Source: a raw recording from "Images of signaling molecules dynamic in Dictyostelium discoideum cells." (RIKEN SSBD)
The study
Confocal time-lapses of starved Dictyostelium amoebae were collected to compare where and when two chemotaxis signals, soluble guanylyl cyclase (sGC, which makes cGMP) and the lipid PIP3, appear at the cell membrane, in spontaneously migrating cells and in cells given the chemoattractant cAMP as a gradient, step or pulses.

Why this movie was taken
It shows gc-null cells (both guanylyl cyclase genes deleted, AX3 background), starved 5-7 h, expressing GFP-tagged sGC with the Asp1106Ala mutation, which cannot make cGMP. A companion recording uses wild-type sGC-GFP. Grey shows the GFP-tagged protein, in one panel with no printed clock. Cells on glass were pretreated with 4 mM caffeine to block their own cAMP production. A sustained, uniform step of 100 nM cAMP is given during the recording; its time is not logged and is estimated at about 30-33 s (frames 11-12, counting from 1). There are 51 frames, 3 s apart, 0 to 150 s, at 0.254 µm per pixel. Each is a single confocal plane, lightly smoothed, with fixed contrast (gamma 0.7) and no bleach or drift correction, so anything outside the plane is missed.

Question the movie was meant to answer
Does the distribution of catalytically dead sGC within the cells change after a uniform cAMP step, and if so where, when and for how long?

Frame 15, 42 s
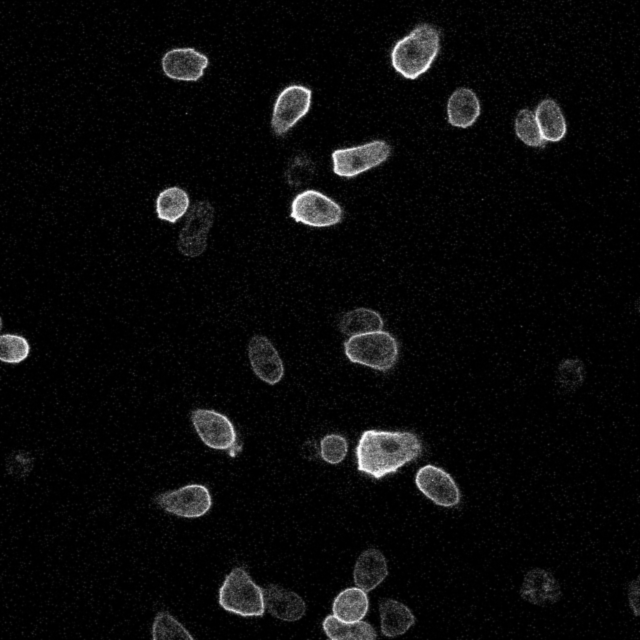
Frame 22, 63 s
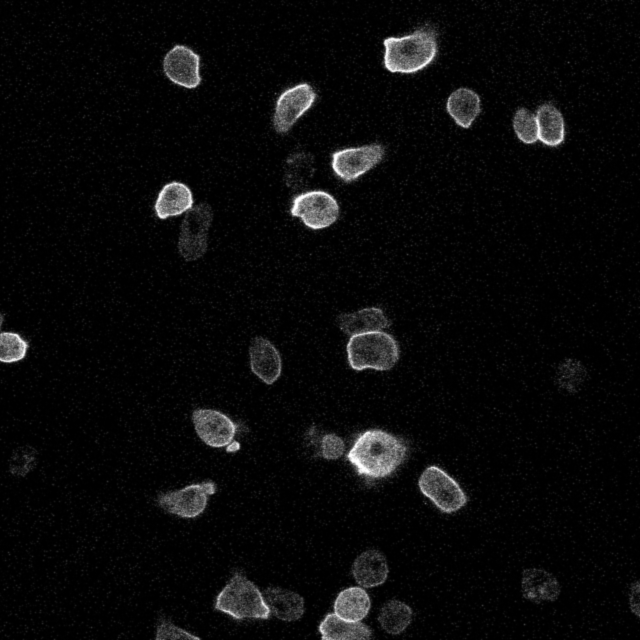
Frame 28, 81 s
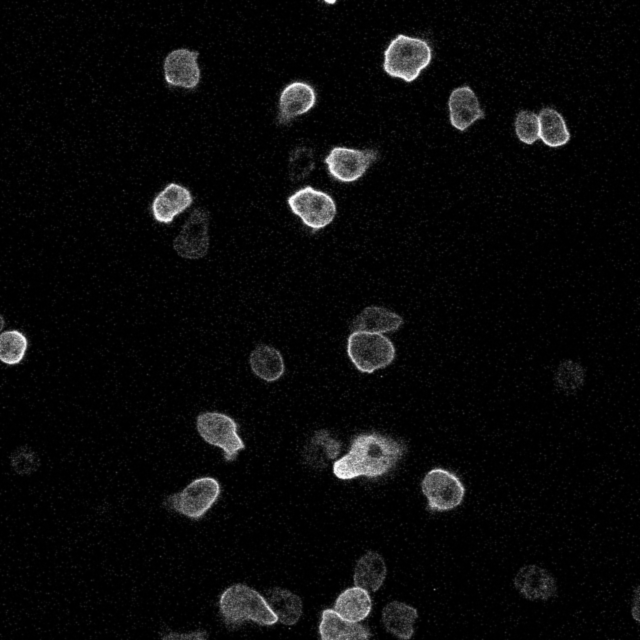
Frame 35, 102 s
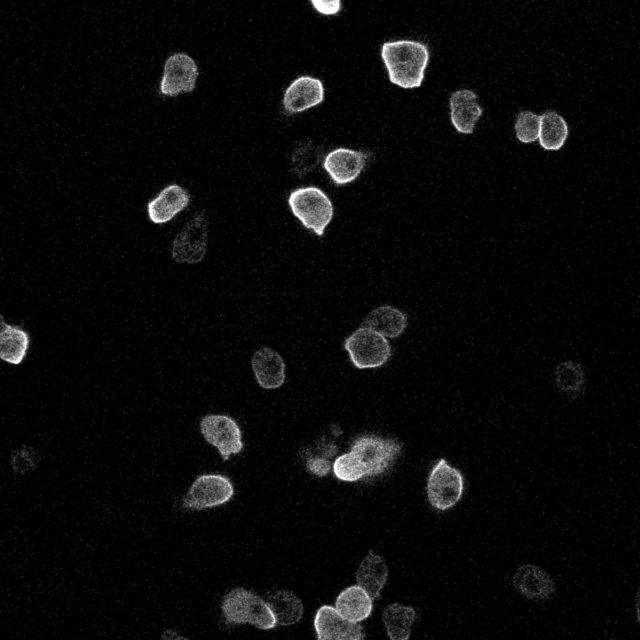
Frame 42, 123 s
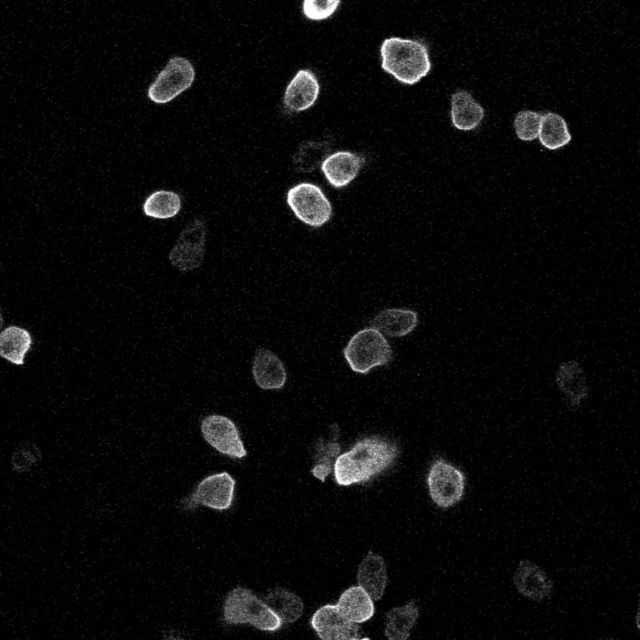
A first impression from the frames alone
Dead sGC is recruited normally but released slowly and incompletely. Seen: most cells become outlined together by 36-42 s while their interiors dim, and roughly half still hold a raised rim at 150 s although the cue is uniform. My earlier notes give a rim-to-interior contrast of about 1.5 before the step, 2.7 at its peak and 2.0 at the end, and say active sGC in the companion recording is back near its starting level by about 48 s. Inference: cGMP may feed back to remove cortical binding sites, or the Asp1106Ala change may itself make sGC bind longer. These are different mechanisms and this movie cannot separate them.

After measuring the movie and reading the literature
Inactive cGMP enzyme lingers at the cell edge
After a sustained, uniform dose of attractant, an enzyme unable to make cGMP stayed at the cell edge well beyond the time the working enzyme had left in 7 of 10 isolated amoebae (in the other 3 it had largely left by one minute), while the working enzyme left within 12 seconds in 8 of 8 cells from one companion movie.

What could not be tested comes first. There is one movie per enzyme, no replicate of dead sGC, no cGMP add-back, no F-actin marker and no FRAP. The two movies also differ in cell shape. The cause is therefore untested.

Seen. When amoebae meet a uniform rise of cAMP, sGC leaves the cytosol for the cortex even when it cannot make cGMP. In 20 tracks the rim-to-interior ratio rises from about 1.54 to 2.6, then remains near 2.1 to 2.3. The first reader's numbers hold. Of 18 tracks measured about 25 s after the rise, 11 keep more than a quarter of it and 7 do not. In isolated cells the count is 7 of 10, against 0 of 6 with working sGC, at both 54-60 and 78-90 s. A measure that does not use the rim agrees: at 54-60 s the interior is 0.73 of its earlier level with dead sGC and 1.04 with working sGC.

Measured against it. By raw first crossing, 9 of 20 dead-sGC tracks fall halfway within 12 s and the median is 15 s, overlapping or near working sGC. Smoothing gives 12 to 90 s, with one cell not reaching half, against 6 to 12 s. The ten isolated cells were picked by hand after the first result. Three of them had lost most rim signal by 54-60 s. Among dead-sGC cells, retention tracks an increase in in-plane area (rho 0.85), and less rounded frames have lower ratios. Dead-sGC cells are rounder before the step and brighter. Brightness-matched cells still differ, but number 4 and 3. 'Recruited normally' is also slightly too strong, since dead sGC peaks a frame or two later; stimulus times are not logged. Late signal is patchy, on about half the perimeter, and may include new recruitment.

Could the image-making produce it? There is no projection, time averaging or excerpting: each frame is a single plane, lightly smoothed, all frames kept. Smoothing cannot create a difference between movies, but a single plane through differently shaped cells can exaggerate one. Splicing, drift and saturation cannot explain it.

Inferred. Loss of cGMP-driven feedback on cortical F-actin is the best explanation, about 60%. An effect of Asp1106Ala on binding remains possible, as the first reader said.

Known. The nearest paper opened, the review PMC10933043, already describes this feedback beside its citations of Tanabe et al. 2018. Both files are called Fig4A, so the source probably plots the comparison, but I could not open it. What is left is the variability between cells, in one movie. It is real and ordinary.

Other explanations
(1) Shape or preparation, about 20%. One confocal plane favours a clean rim in rounder cells. Dead cells were rounder already before the step (solidity 0.96 vs 0.87, p=5e-5), so there is almost no overlap to match. Dead frames with low solidity have lower late ratios (1.14, 1.25, 1.47 for below 0.93, 0.93-0.96, above 0.96; the first is 7 frames from 2 cells). Strongest against my reading: among dead cells retention tracks growth of the cell's in-plane area (rho 0.85, p=0.0016, n=10, one of several correlations tried). Per-cell retention vs solidity is not significant (rho 0.18, p=0.63). Against this rival: values are relative to each cell's own pre-step ratio. Cytosol depletion agrees, though WT flattening can raise WT interiors (up to 1.6 in cells 7 and 32). 
(2) Asp1106Ala itself slows unbinding, about 10%: untestable here. 
(3) Expression, about 5%: dead cells are brighter (0.30 vs 0.16, p=0.009), but within dead cells brighter does not keep more (rho -0.44, p=0.20), and brightness-matched cells differ: 0.97, 0.94, 0.68, 0.15 (4 dead) vs -0.20, -0.28, -0.15 (3 WT). 
(4) New patchy recruitment at protrusions rather than failure to release: supported in some cells (cell 19 falls, then rises), and compatible with the main explanation; not separable without FRAP. 
(5) Bleaching, drift, saturation or splicing: under 5%.

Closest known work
Nearest opened: PMC10933043. Same: sGC reaches the membrane via F-actin; cGMP through GbpC destabilises F-actin, closes a delayed negative feedback and sets the refractory period. Different: no dead-sGC time course in the passages read. What is left as possibly new: the cell-to-cell variability and patchy late re-recruitment of dead sGC. 
PMC2729408 (opened): sGC-delta-cat in gc-null cells makes no cGMP yet localises to the leading edge; no decay after a uniform step. 
PMC11988041 (opened): sGC localisation and cyclase-independent role; no release kinetics. 
PMC7725310 (opened): pseudopod kinetics similar in gc-null and gbpC-null; no sGC imaging in passages read. 
PMC13696953 (opened): calcium peak in gca/sgc-null not significantly changed; different readout. 
PMC7465517 (opened): cGMP and myosin; no sGC release. 
PMC545927 (Veltman 2005), PMC1679685 and PMC2265585: tried, not in the open collection.

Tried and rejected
Withdrawn: a 'more than fivefold in the median' slowing for all cells; the unsmoothed first-crossing median over 20 tracks is 15 s against 6-9 s, and only smoothed values in the 10 hand-picked isolated cells give about 50 s against 9 s. Rejected: a uniform lasting ring. A 4-pixel mean rim gave the same trend with lower contrast (1.05, 1.5, 1.3). A check's group test crashed and was redone in checks. Shape matching failed for lack of overlap. Whole-cell totals and areas in WT are unreliable because segments merged (area ratios 2.5 and 3.8 in cells 36 and 38).

